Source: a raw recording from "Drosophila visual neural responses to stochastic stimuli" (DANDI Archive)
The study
The authors alter ion channel expression in single cell types of the Drosophila motion-detection circuit and ask how the timing of excitatory and inhibitory inputs relates to the speed tuning of motion detection. Direction-selective T4 cells receive excitation from Mi1 and Tm3 and inhibition from Mi4 and CT1.

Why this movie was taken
It is one of many recordings, from manipulated and control flies, made to measure neural activity during visual stimulation. This living female overexpresses the potassium channel slowpoke in Mi1. Two-photon imaging (930 nm) of the optic lobe shows GCaMP6f in Mi1 neurons, brighter when calcium rises. There is one fluorescence panel. The clip is an excerpt (raw frames 1087-1866 of 11576), 0 to 59.69 s, 195 frames, each averaging 4 raw frames (about 0.31 s at the stated 13 Hz; a series header says 3 Hz, taken to be an error). Frames appear already motion-corrected, which can leave black margins and jumps; 1 px smoothing, fixed contrast, 2x enlargement. Horizontal stripes or uniform flicker are probably stray stimulus light. Stimulus content and times, scale and orientation are not recorded; the view may be mirrored.

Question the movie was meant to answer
Does fluorescence in these Mi1 neurons change during the session, and if so where and when?

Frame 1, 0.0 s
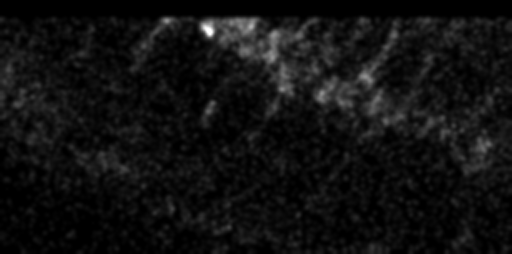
Mi1 neurons repeat across the medulla, one per column, each sending a thin axon through the layers with arbors at a few fixed depths. From other work, L1 releases glutamate onto Mi1 through an inhibitory chloride channel, so brightening silences L1 and frees Mi1 to depolarize. Calcium then enters Mi1 and drives acetylcholine release onto T4 dendrites in layer M10, giving T4 part of its fast excitation. Slowpoke is a BK potassium channel opened by calcium and depolarization together; extra copies should repolarize Mi1 sooner, probably shortening or shrinking its calcium responses and shifting the timing that T4 compares with its inhibition. Without a control fly here, this movie alone cannot isolate that effect.

Right now the Mi1 population gives a weak, patchy GCaMP6f signal. The neurons' processes form a clumpy oblique band, probably one arbor layer, with thin slanted neurites joining it that look like Mi1 axons between layers; a second, much fainter band may be another layer, though which ones cannot be told. One compact spot far outshines the rest, perhaps a densely labelled process. A single frame cannot separate high calcium from more indicator or membrane, so this serves as a reference rather than proof of rest.

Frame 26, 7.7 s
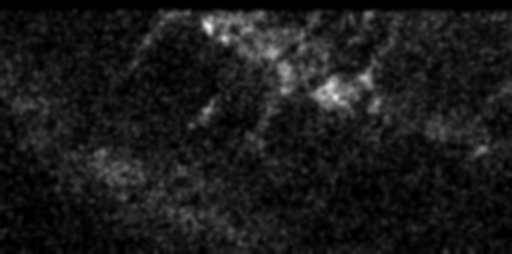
Some Mi1 neurons may raise their calcium near the end of this interval, but a shift of the imaged plane explains the pattern at least as well. The main arbor band is weakest at about 3.4 to 5.5 s, then gains about half by 6.5 to 7.7 s. At 6.5 s one clump shines; at 7.7 s its neighbour reaches about twice its starting level, and the fainter second band peaks at 7.4 s. A rise in both bands would fit depolarization spreading along each axon to arbors at several depths.

The far part of the main band does the opposite: between 6.8 and 7.7 s the clump that shone first and the next one out lose half or more of their signal, while different axon segments come and go. Clumps brightening on one side as others fade on the other is what a tilting or shifting plane would give, so the switch does not show activity travelling between columns. Mi1 columns responding to separate small parts of visual space could also differ, yet no stripes or sudden glow mark stimulus light here, so any calcium rise may be spontaneous. The compact bright spot faded and partly returned, so dense labelling alone does not explain it.

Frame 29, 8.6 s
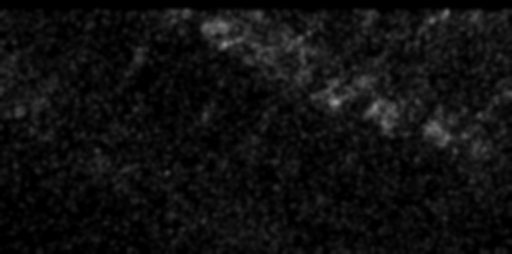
Mi1 neurons show a fall in the signal they had gained, but much of it is probably tissue moving through the imaged plane rather than calcium clearance. The main band loses about a third of its signal between 7.7 and 8.6 s, and the second band fades most, largely by 8.0 s. The brightest clump drops by about a quarter at 8.0 s and to under half of its 7.7 s level by 8.3 s. A fall within about a second is plausible for GCaMP6f, whose own unbinding takes a few hundred milliseconds, so channel closure and calcium pumping could contribute.

The fall is not shared along the band, as Mi1 repolarizing in every column would require. Two clumps farther out, which had dimmed as the brightest one rose, recover to nearly twice their 7.7 s level by 8.6 s, and the axon segments fade at the same time. This mirror image of the earlier change fits the plane swinging back. Neighbouring columns could be responding at different times, and extra slowpoke could hasten repolarization, but nothing here tests either.

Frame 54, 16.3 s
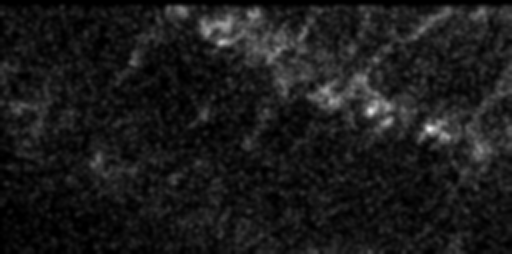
Mi1 arbors in one or two columns may gain calcium at the end of this interval, while most of the population shows no lasting change. The far clump of the main band is dim at 15.1 s, then by 16.3 s exceeds its earlier levels, and its neighbour brightens less. Axons look similarly sharp at 13.8 s, when the far clump was dimmer, so focus alone is a weaker explanation, though one frame cannot exclude it. If real, local release from L1 inhibition could depolarize these columns, raising their drive onto T4. The second band does not brighten with them, but it may belong to other columns.

At 13.8 and 16.3 s, one Mi1 axon can be followed into the main band, supporting an arbor fed by columnar axons. Between about 12 and 13.2 s the tissue slides by several times its usual jitter, axons vanish and clumps blur, and the band loses about half its signal, so that dimming is tissue movement. The band, axons and second band had already recovered together by about 10 to 11 s, again without a separate change in one column.

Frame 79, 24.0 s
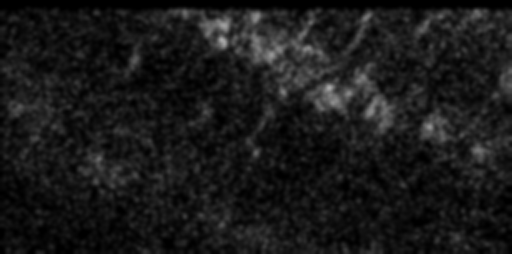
Mi1 neurons show no calcium change here that spreads across the population: the main arbor band keeps roughly the same overall level and the second band stays faint. A strong shared depolarization should lift many columns together for longer than a moment, so none is evident.

The far clump loses its 16.3 s brightness by 17.5 s, partly recovers, dips at 22.8 s and partly returns. Its average nevertheless stays clearly above that before 15 s, as does its neighbour's, while clumps near the band's other end change less. A gain held for eight seconds in one stretch of the band, after the tissue slid at 12 to 13 s, fits those terminals settling nearer the imaged plane better than a lasting depolarization of a few columns. One middle clump flares at 19.4 s for a single frame, in a view where different axon segments appear, and a compact spot in another stands out at 18.8 s and is weaker by 20.3 s. Depolarization of a whole Mi1 terminal would probably brighten more of the arbor for longer, so processes crossing the plane fit better.

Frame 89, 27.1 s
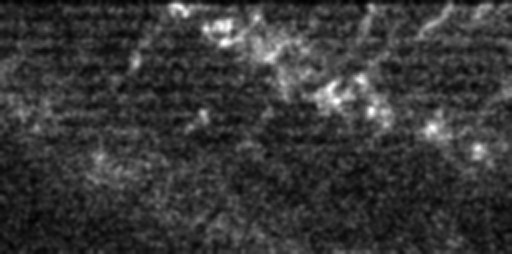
Many Mi1 neurons probably raise their calcium together at the end of this interval, the first change here shared along the whole main arbor band. Stimulus light almost certainly comes on first: at 26.8 s fine stripes appear where there were none and the dark tissue begins to glow, reaching about four times its earlier level at 27.1 s. The arbors, after a brief dip at 26.5 s, hardly change at 26.8 s, then about double their signal above the surrounding tissue by 27.1 s. Stray light would add a uniform or striped glow, so this extra gain in the arbors is GCaMP6f.

The likely cause is L1 hyperpolarizing at light onset and releasing less glutamate, which would free Mi1 across many columns to depolarize and excite T4. A delay of about 0.3 s fits GCaMP6f. All the main band's clumps gain, and patches of the second band brighten beyond the background too, as expected if depolarization reaches arbors at several depths. Axons also sharpen, so a focus shift may add to the rise; the stimulus itself is not recorded.

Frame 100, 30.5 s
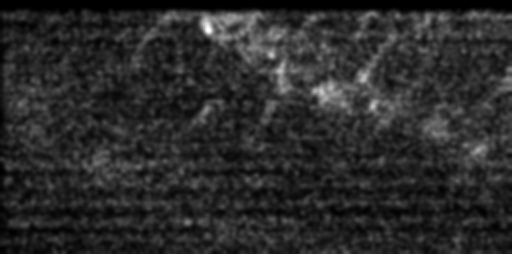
Mi1 neurons do not hold the shared calcium rise of 27.1 s, although the light stays on. The arbors lose more than half of the gain by the next frame, 27.4 s, and then hover slightly above their level before the light, while the stripes and the glow of the dark tissue persist. A brief peak and a low plateau under continuing light is how Mi1 behaves in other work: its GCaMP6f signal jumps at a light step and decays to a plateau within 2 s (PMC6845231). Here the drop is faster, which extra slowpoke could favour by repolarizing Mi1 sooner, but tissue movement at the same moment could exaggerate it and this movie alone cannot test the channel.

Different stretches of the neurons alternate in the imaged plane. The curved axon and the compact spot at the band's near end are clear at 27.7, 29.8 and 30.5 s but weaker between, so tissue movement probably drives much of the local flicker, including the far clumps fading by 30.5 s. An axon meeting the band at a small swelling at 29.8 and 30.5 s again supports columnar axons feeding this arbor layer.

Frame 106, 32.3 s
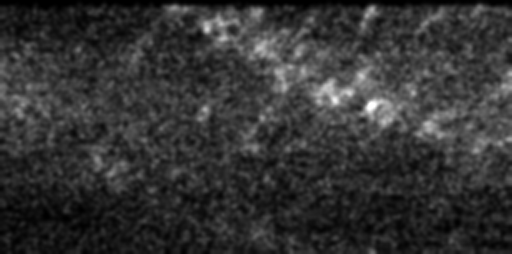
Mi1 neurons keep a low calcium level until the end of this interval, then probably begin a shared rise as the stimulus light changes. The fine stripes weaken from 31.4 s and are gone at 32.0 s, about 5 s after they appeared; the dark tissue still glows, now in broad bands, so light is still reaching the detector but in a different pattern. The main arbor band, steady until 31.7 s, gains about a quarter over its surroundings at 32.0 to 32.3 s. In 30.5 and 32.0 s, when the same axon meets the band at its swelling, both middle and far clumps are brighter in the later view, so a small shift in depth is not the whole cause. If the new light pattern is brighter, L1 would release less glutamate and Mi1 would depolarize, but its brightness is not known.

At 32.3 s one clump looks like a ring with a bright side, perhaps varicosities around a columnar terminal. Its brightest point sits on that side at 30.8 to 31.4 s, on the opposite side at 32.0 s, then returns. Calcium entering a whole terminal should lift both sides, so processes crossing the plane, plus noise, fit that swap better.

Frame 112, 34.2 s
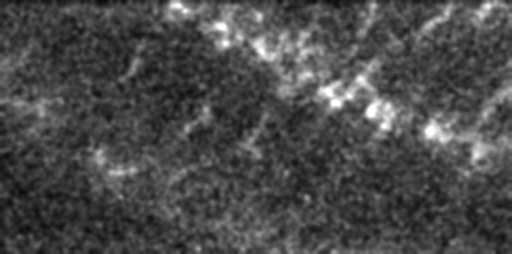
Mi1 neurons raise their calcium along the whole main arbor band, the strongest shared rise so far. The arbors' signal above the surrounding tissue climbs by about 40% between 32.3 and 34.2 s, with a dip at 33.5 s, so that by 34.2 s it is about half again as high as its average while the stripes were present. Every large clump is involved, the far ones most. Views as sharp as these also occurred during the stripes, with much dimmer arbors, so refocusing cannot explain the rise, although it adds flicker. Patches of the second band gain as well, which fits depolarization reaching several arbor layers. The rise began as the stripes gave way to broad bands of stray light, so the likely cause is a change in the stimulus that lowers L1's glutamate release; T4 should then receive more excitation.

The anatomy is clearer. At 33.8 s thin neurites leave two middle clumps on the side facing the second band, as expected if Mi1 axons pass through this arbor layer toward another. They fade by 34.2 s while the clumps stay bright, so the plane still shifts beneath the sustained calcium rise.

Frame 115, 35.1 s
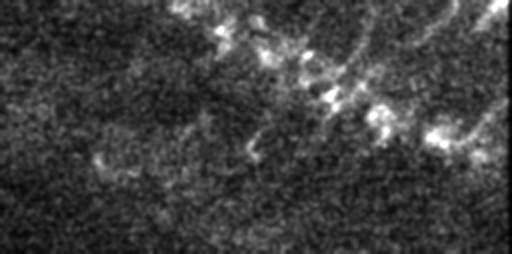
Mi1 neurons hold the calcium rise: the main arbor band stays about half again as bright, above its surroundings, as it was during the stripes. Its clumps weaken slightly at 34.5 s, are stronger at 34.8 s and mostly hold at 35.1 s. A dip and recovery within about 0.6 s is fast for GCaMP6f, and axons change differently from arbors, so tissue movement probably causes most of that flicker. The arbors are bright at 34.8 s while axons are weaker and the background is no higher, so neither sharper axons nor stray light explains the level. A maintained depolarization, keeping excitation on T4 for more than two seconds, is the better reading; the light pattern has stayed free of stripes throughout. The nearer part of the second band fades by 35.1 s, but its signal is small and follows the plane closely.

By 35.1 s the curved Mi1 axon runs unbroken into the last large clump, and another axon reaches the band beside a ring-like group of varicosities. Both support columnar axons feeding this arbor layer. The axon-linked clump was already bright at 34.8 s, when its axon was barely visible, so the axon's return probably reflects the plane rather than a calcium wave.

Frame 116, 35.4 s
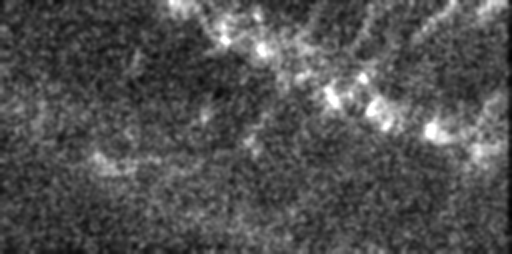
Mi1 neurons show no further shared calcium change over this 0.3 s: most of the main band's large clumps stay bright while the finer processes around them rearrange. The curved axon, continuous into the last large clump at 35.1 s, is now faint and broken, yet that clump keeps a bright core. A thin axon could clear calcium faster than its arbor, having more membrane for its volume. However, the ring-like varicosities beside the other axon largely disappear as a neighbouring spot brightens, and the second band loses its sharp hooked process while a faint neurite extends farther elsewhere. Such opposite changes fit tissue moving through the imaged plane better than Mi1 repolarizing.

This supports the 35.1 s reading that the axon's visibility follows the plane. The arbors together remain far above their level during the stripes, so the calcium rise is still held, and with it probably the excitation of T4. Dense arbor membrane and indicator would explain why some cores are always brighter than others, but not this common gain.

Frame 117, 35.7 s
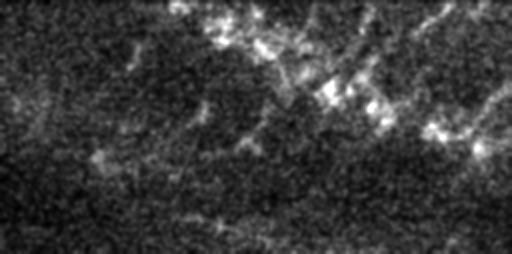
Mi1 neurons keep their raised calcium without a further shared change over this 0.3 s; their finer processes come back into the imaged plane. The curved axon, broken at 35.4 s, again runs unbroken into the last large clump, with small swellings near the junction that may be varicosities. Other axons and short neurites between the two bands sharpen with it, while the tissue between them darkens, so stray light is not the cause. Depolarization could brighten axons, but it should also lift the arbor they feed. Instead, that clump's single bright core becomes two smaller ones and its total falls somewhat, as the compact spot beyond it brightens.

This redistribution is anatomical, and it leaves the band as a whole unchanged: summed over the large clumps, the arbors are as bright as at 35.4 s. The maintained calcium therefore rests on the whole population rather than on any one core. A faint process also appears beyond the second band, perhaps a deeper or shallower Mi1 arbor, though its layer cannot be told.

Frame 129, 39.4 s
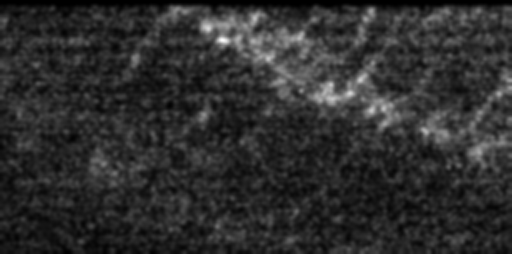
Mi1 neurons lose calcium along the whole main arbor band after the stripes return. The arbors stay at their highest level to 36.3 s. At 36.9 s, about 5 s after they vanished, the fine stripes come back; the clumps still shine at 37.2 s, then fall from 37.5 s and keep falling, losing about a third of their signal above background by 39.4 s. Patches of the second band fade with them. One axon near the middle of the band stays about as clear from 36.3 to 39.4 s, so defocus does not explain the fall. If the striped light is dimmer, L1 would resume releasing glutamate, Mi1 would repolarize in many columns and T4 would be excited less; extra slowpoke might hasten this, untested here.

The order is the reverse of 32 to 34 s, when the stripes ended and the arbors brightened, so the stimulus change is the simplest common cause. The tissue is slightly displaced at 37.5 to 38.2 s and again at 39.4 s, yet the arbors go on dimming between, when it has moved back. The compact spot recovers at 38.2 s before weakening, probably as the plane shifts.

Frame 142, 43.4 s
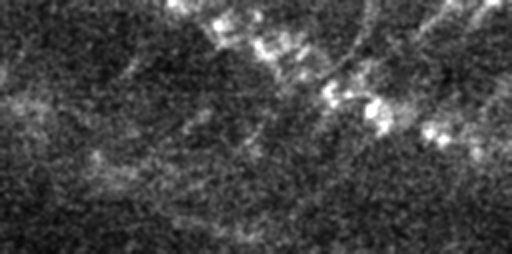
Mi1 neurons raise their calcium across the main arbor band at the end of this interval, again just as the stripes stop. The arbors first sink slowly to a low plateau at about 41 to 41.8 s, as expected if Mi1 stays repolarized under the striped light. The stripes weaken at 41.8 s and are gone at 42.2 s, about 5 s after they returned. The arbors gain at 42.2 s, dip unevenly at 42.8 s, and by 43.4 s stand about 70% higher above their surroundings than at 41.8 s, with clumps along nearly the whole band shining. The curved axon is already sharp at 42.8 s, yet the arbors gain much more over the next 0.6 s, so refocusing is not the main cause. The second band and the faint process beyond it also become clearer.

This repeats the sequence at 32 s, and the reverse followed when stripes came on at 36.9 s. A stimulus alternating about every 5 s, with L1 releasing less glutamate onto Mi1 in the stripe-free half, would explain all three. That half is probably the brighter one, because Mi1 responds to light increments in other work, but the stripes do not report brightness directly.

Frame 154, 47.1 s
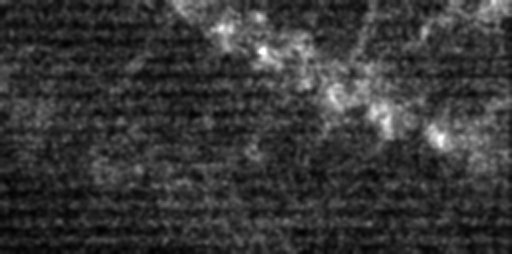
Mi1 neurons hold their raised calcium through most of this interval rather than losing it. The main arbor band wavers but stays well above its level under the stripes from 43.4 to 46.8 s, and is nearly as bright at 46.8 s as at 43.4 s, so Mi1 probably stays partly depolarized and keeps exciting T4 for as long as the stripes are absent. Individual clumps trade brightness within this plateau. At 47.1 s the fine stripes return, about 5 s after they stopped, and the arbors are weaker in that frame, though they are still above their earlier low. One frame cannot tell a calcium fall from a shift of the plane.

Much of the frame-to-frame change is movement: the arbors blur at 44.6 s and recover at 45.2 s. The varicosities beside the curved axon's junction appear as a cluster, a ring, one spot, then an open ring by 47.1 s, which fits different slices of one terminal better than shifting calcium.

The timing matches the fall after the stripes of 36.9 s, when Mi1 took more than half a second to dim clearly.

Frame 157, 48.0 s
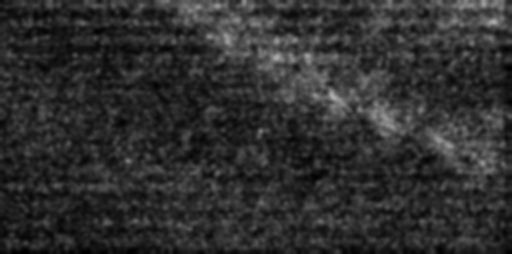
Mi1 neurons probably lose calcium along the main arbor band after the stripes return, and tissue movement then adds to the dimming. All the large clumps are weaker at 47.4 s than at 47.1 s, and still weaker on the whole at 47.7 s. The fairest comparison is 47.7 s, when an axon near the middle of the band is nearly as clear as at 47.1 s and separate clumps with ring-like varicosities are again visible: the arbors have lost about a third of their signal above background. That fits Mi1 repolarizing in many columns and exciting T4 less, as after the stripes of 36.9 s. The fall is quicker this time, but the tissue also begins to slide at 47.4 s, so its speed cannot be trusted.

The further drop at 48.0 s is not good evidence of calcium clearance. The axons vanish while the terminals smear into streaks running along the band, as expected if the tissue moved during the averaged frames and spread each arbor's signal.

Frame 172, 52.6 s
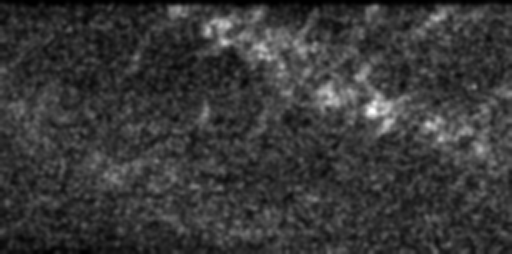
Mi1 neurons keep low calcium while the stripes last, then probably begin a third shared rise when they stop. The early recovery is mechanical: the tissue lies farthest out of place at about 48.3 to 49.2 s, and terminals smeared at 48.0 and 48.6 s separate into clumps by 49.5 s. Even after the axons return at about 50.5 s, the arbors stay weak, close to their low under the stripes of 41 s, so Mi1 is probably repolarized, not just out of focus. Bright cores appear in a few clumps at 51.1 s and soften by 51.7 s, which fits the plane still shifting.

The stripes persist to 51.7 s and are gone at 52.0 s, about 5 s after they returned. The arbors are low in that frame, then gain about 40% over their surroundings by 52.3 to 52.6 s, mostly in the middle clumps, while the lit background breaks into broad bands. Patches of the second layer also become clearer. The same order occurred at 32 and 42 s, which makes a chance coincidence unlikely: Mi1 probably depolarizes and excites T4 in the stripe-free half of the stimulus.

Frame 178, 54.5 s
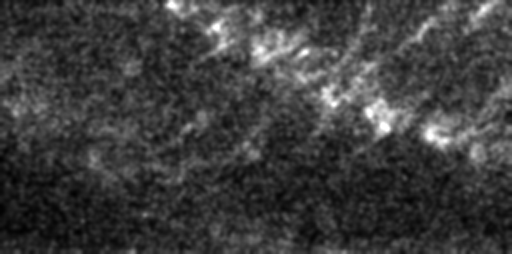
Mi1 neurons complete their shared calcium rise and hold it through this interval. The arbors' signal above the surrounding tissue jumps by about 40% at 52.9 s, then stays close to that level to 54.5 s, with the far clumps joining the middle ones. Axons sharpen and the tissue between them darkens at 52.9 s, so refocusing contributes to the jump, but the arbors stay bright for about 1.6 s while axons vary. The level matches the earlier stripe-free plateaus, so Mi1 in many columns is probably depolarized again and exciting T4.

One terminal keeps two bright cores, probably varicosities. The upper dominates at 53.5 s and the lower at 53.8 and 54.5 s, too fast a swap for separate calcium events. A thin neurite repeatedly leaves the lower core toward the second band, supporting a Mi1 axon passing through this layer.

The fine stripes do not return. The stray light at 53.5 and 54.2 s forms broad bright and dark zones instead, typical of the stripe-free phase, so these frames agree with the link between light phase and Mi1 calcium.

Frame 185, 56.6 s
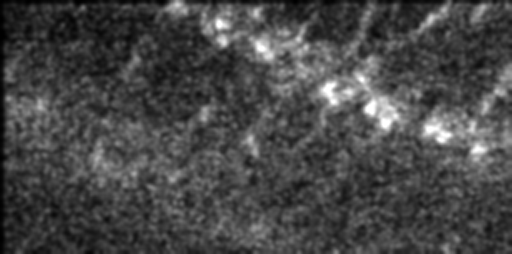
Mi1 neurons keep their raised calcium along the main arbor band, with no lasting shared change. The clumps soften by 54.8 s, recover unevenly, dip at 56.3 s and brighten at 56.6 s. That last step coincides with a higher background, so it is no firmer than earlier flicker. Together with the preceding interval, the arbors have stayed at this level for almost 4 s, all of it free of fine stripes, and about as high as in the stripe-free plateau of 43 to 47 s. Continued depolarization and excitation of T4 is the likely meaning; a plane that happened to stay favourable in both plateaus, but in neither striped phase, is a poorer explanation.

The clearest gain is anatomical. At 55.1 s a thin neurite runs from the two-core terminal well past the second layer's nearby patches, then mostly disappears, strengthening the reading that Mi1 axons continue through this arbor layer.

The curved axon heads for the gap beside the last large clump at 56.0 s, but by 56.6 s its broken path points to the compact spot, now brighter. That spot may be one of its varicosities, so my 35.1 s assignment of the axon to the clump was too firm.

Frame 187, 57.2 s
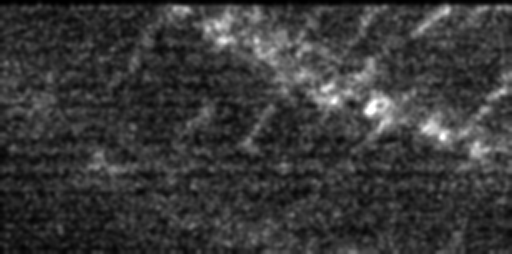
Mi1 neurons have hardly lost calcium yet, although the stimulus light changes in this interval. At 56.9 s the fine stripes return, about 5 s after they stopped, and the uneven glow of the stripe-free phase settles. The arbors' signal above the surrounding tissue stays within a few percent of its 56.6 s level through 57.2 s. After the stripes of 36.9 s the arbors likewise held for one more frame before falling, a delay that would fit the time GCaMP6f needs to release calcium as well as the time Mi1 needs to repolarize. By 57.2 s one of the middle clumps and one toward the band's far end are weaker, but others are not, so a small shift of plane is enough to explain them.

The two-core terminal becomes a ring around a dark centre, with a neurite leaving its lower side toward the second band. A separate neurite sharpens into a straight segment ending in a small foot near that band, probably a Mi1 axon approaching its next arbor.

The curved axon reaches the compact spot at 56.9 s but points toward the last large clump at 57.2 s, so its target remains unresolved.

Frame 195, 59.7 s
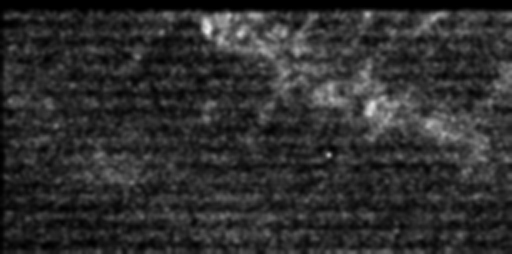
Mi1 neurons lose calcium along the main arbor band as the striped light continues, so the clip ends in another shared fall. The arbors weaken from 57.5 s, are about a fifth down by 57.8 s and about a quarter down by 58.5 to 58.8 s. An axon near the middle of the band stays about as clear from 57.2 to 58.2 s, so defocus does not explain the early fall. If L1 resumed releasing glutamate, these columns would repolarize and excite T4 less. The arbors partly recover at 59.1 s, and the two-core terminal is bright again at 59.4 s, so the fall is not perfectly uniform. By 59.7 s that terminal blurs, the compact spot and curved axon nearly vanish, and the tissue is displaced, so the last frame also reflects a changed plane.

At 59.4 s the terminal shows two cores on a partial ring, so the ring and the paired cores are probably one set of varicosities seen at different depths.

Stripes have been present since 56.9 s, and this is the third time their return, after 36.9 and 47.1 s, is followed by dimming, just as their end at 32.0, 42.2 and 52.0 s was followed by brightening. Mi1 calcium therefore probably follows the stimulus cycle.

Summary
Mi1 neurons repeat by column, carrying signals along axons to arbors at several medulla depths. In other work, light increments silence L1 and free Mi1 from glutamate-gated inhibition, with GABA receptors also shaping its response (PMC6845231); calcium then drives acetylcholine release onto T4. Extra slowpoke should repolarize Mi1 sooner, but this movie alone cannot show that.

The Mi1 arbors form one main band, with a fainter band that is probably another layer. Until 26.5 s no stimulus light is evident, and the arbors show uneven changes that tissue movement largely explains. At 26.8 s stray light appears, with fine stripes, and stays on; the arbors peak at 27.1 s and fall back at once. From then on the light alternates about every 5 s between a striped and a stripe-free pattern, and Mi1 follows it. The arbors rise after the stripes end at 32.0, 42.2 and 52.0 s, stay bright until they return at 36.9, 47.1 and 56.9 s, then dim. Smearing at 48.0 s and displacement at 59.7 s deepen two of the falls, and local flicker mostly follows the plane.

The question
Yes. Fluorescence in these Mi1 neurons changes along the whole main arbor band, probably as a response to the stimulus. There is a brief rise at light onset, 27.1 s, then three sustained ones, at about 32 to 37, 42 to 47 and 52 to 57 s. During these the arbors' signal above the surrounding tissue is roughly 25 to 50% higher than in the striped periods before 47 s. It stays about 20 to 45% higher when equally sharp views are compared. The weak period from 47.5 to 52 s is partly movement. Arbors gain more than the dark tissue, so stray light is not the cause. The second band follows the same cycle, more noisily. In another fly with the same manipulation Mi1 is also brighter in the stripe-free halves, but the stripes do not say which half is brighter light. Nothing here assigns a change to slowpoke.

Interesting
1. Terminals sometimes look like rings or paired cores around a dark centre (27.1 s, 59.4 s). Mi1 varicosities may surround unlabelled partner processes. I am moderately confident in the shape, but not in its cause. Volumetric imaging with a second colour in T4 or other columnar cells, or a comparison with connectome reconstructions, would test this.

2. The response at light onset lasts about one frame, whereas the three later ones are held for about 4 s. Mi1 may adapt quickly to a first step from darkness yet signal the later light level steadily, or movement may have cut the first response short. In other work Mi1 shows a transient and then a plateau within one light step (PMC6845231). Confidence is low. Repeated known steps from darkness and from grey, with and without extra slowpoke, would test it.

3. After the stripes return at 36.9 s the arbors take about 4 s to reach their low, much slower than GCaMP6f unbinding. Mi1 may repolarize gradually, or calcium may clear slowly from its terminals. Confidence is moderate for the slow fall and low for the cause. Voltage imaging in Mi1 beside calcium, in control and slowpoke flies, would separate them.

